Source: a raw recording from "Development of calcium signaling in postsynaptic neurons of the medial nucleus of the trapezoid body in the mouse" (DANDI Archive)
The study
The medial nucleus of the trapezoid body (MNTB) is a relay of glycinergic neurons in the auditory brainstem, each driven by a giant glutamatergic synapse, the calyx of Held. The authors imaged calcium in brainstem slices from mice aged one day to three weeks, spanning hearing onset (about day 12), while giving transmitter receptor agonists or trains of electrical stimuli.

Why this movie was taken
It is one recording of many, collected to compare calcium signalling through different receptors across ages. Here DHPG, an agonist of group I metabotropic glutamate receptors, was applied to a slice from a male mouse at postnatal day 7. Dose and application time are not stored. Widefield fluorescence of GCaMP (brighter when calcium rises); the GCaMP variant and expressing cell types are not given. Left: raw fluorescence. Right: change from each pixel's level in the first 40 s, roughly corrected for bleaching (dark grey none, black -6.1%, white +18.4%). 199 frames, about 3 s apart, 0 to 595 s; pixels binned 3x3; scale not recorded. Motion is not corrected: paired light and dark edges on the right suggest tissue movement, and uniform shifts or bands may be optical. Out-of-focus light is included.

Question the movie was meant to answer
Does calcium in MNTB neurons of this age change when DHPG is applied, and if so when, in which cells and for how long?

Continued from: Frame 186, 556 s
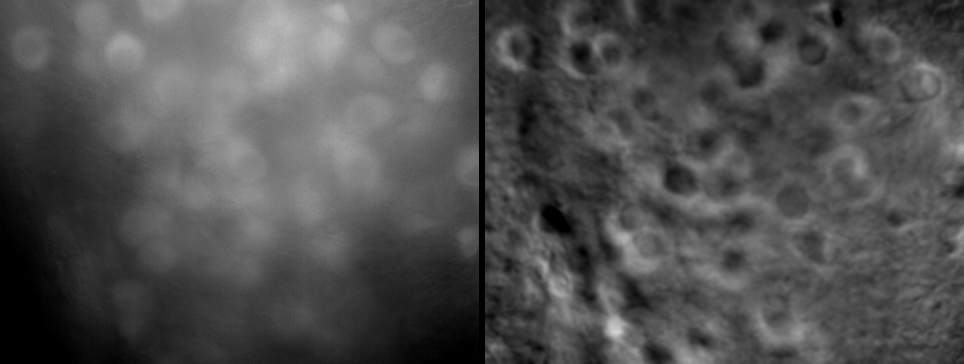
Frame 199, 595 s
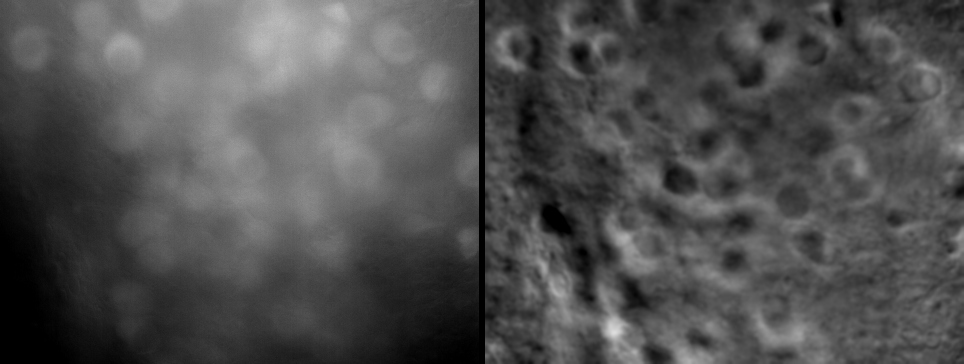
The MNTB cells end the recording close to their starting signal, with no new recruitment and no second release of calcium. Central and upper-left somata finish 2 to 5% below it, those at the right margin still 2 to 3% above it, and the tissue around them near it. The rim of the outer upper-right cell weakens and the ring in the lower-left-of-centre pair fades a little more. The dark interiors cannot be read as calcium below rest: the tissue has spread outward by about 4% since the start and lost fine detail, so defocus or soma swelling, which would dilute GCaMP, explains them at least as well. Bleaching may contribute in single cells, but the field as a whole has not faded.

Over the whole movie, many but not all cells raised calcium, starting near 96 s. New recruitment was scattered and lasted until about 350 s, with the last cells peaking just before 400 s; individual elevations lasted about two and a half to five minutes at half height. That fits slow mGluR-Gq signalling with cell-specific supply and clearance. Without the application time, however, DHPG remains the probable rather than proven cause, and the end of the response could be desensitization, store depletion or washout.

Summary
MNTB principal neurons relay input from calyces of Held. DHPG should activate their group I mGluRs, which typically couple through Gq and IP3 to release calcium from stores, with possible added entry through membrane channels. The cells showed no convincing response until 96 to 108 s, when a lower-left and a central soma raised their calcium. Recruitment then spread slowly and without a travelling front: upper-left and central cells by 177 s, upper cells by 189 to 234 s, the low, far-left and right-of-centre cells by about 276 to 313 s, and the right margin and lower edge from about 320 to 350 s. Most measured cells reached half of their peak between 210 and 275 s, and somata in the right third about a minute later than the rest. The haze around them rose too, so that the whole field peaked about 7% above baseline near 330 s. The earliest responders held their signal until about 300 s and only looked fainter as this glow grew. Left and central cells then fell while those at the right were still rising to peaks near 390 s. Elevations lasted about two and a half to five minutes at half height. By 595 s the field was near its starting level. Extrusion probably outpaced a supply reduced by desensitization, store depletion or washout. The tissue spread outward by about 4% and lost focus, which makes the final levels of single cells unreliable.

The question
The movie answers this partly. Calcium clearly rises in many, but not all, somata: the 0 s frame is flat, 177 s shows a few filled bright cells, and 313 s shows widespread responses. Opposite changes after 313 s, as when the lower cell of the lower-left-of-centre pair brightens while the upper one dims, rule out a purely optical cause. However, the application time is not stored, so neither DHPG as the cause nor the latency can be established, and no antagonist was used here. Other recordings help only partly. When AMPA was given to a slice from the same mouse, 16 somata all reached half height between 174 and 186 s. If both drugs were delivered on the same schedule, which is not recorded, the main DHPG recruitment would follow drug arrival, but the two cells active by 108 s would precede it and could be spontaneous. Two DHPG recordings from other mice of this age show no comparable recruitment of filled somata, so the response is not shown to be general. Cell identity rests on shape and packing. Exact durations are uncertain because out-of-focus light adds to each soma and the late rims around dark centres probably reflect defocus or swelling.

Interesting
1. Neighbouring cells responded minutes apart, with a late bias to the right, whereas AMPA recruited cells in the same mouse within seconds of each other. This could mean differing mGluR coupling or store filling, or uneven drug access in this slice. The stagger is well supported; its cause is not. Co-applying a tracer dye, reversing the flow and repeating the application would show whether the order follows the cells or the perfusion.

2. Individual elevations far outlasted both usual GCaMP decay and the bursts of several seconds that MNTB neurons fire in vivo before hearing (PMC8871368), suggesting continuing store release, calcium entry or repeated firing. In cultured cortical neurons, store-operated entry sustains the DHPG signal (PMC5735122), and in hippocampal neurons the release itself can use ryanodine-sensitive stores instead of IP3 (PMC3197673). I am fairly confident of the prolonged elevation, not of its source. Calcium-free solution, store depletion with a SERCA blocker, ryanodine, TTX, and patch recording during imaging would separate these.

3. Some somata never rose visibly, most clearly one just above the first responder, which stayed dark while the haze around it brightened. The soma that became a dark disc right of centre is not one of these: it rose late, to about 10%. The silent cells could lack effective mGluR coupling or be unhealthy, too deep or another cell type; I am unsure which. A later depolarizing challenge in the same cells, then staining for mGluR1, mGluR5 and cell markers, would test this, ideally with confocal z-stacks to exclude defocus.

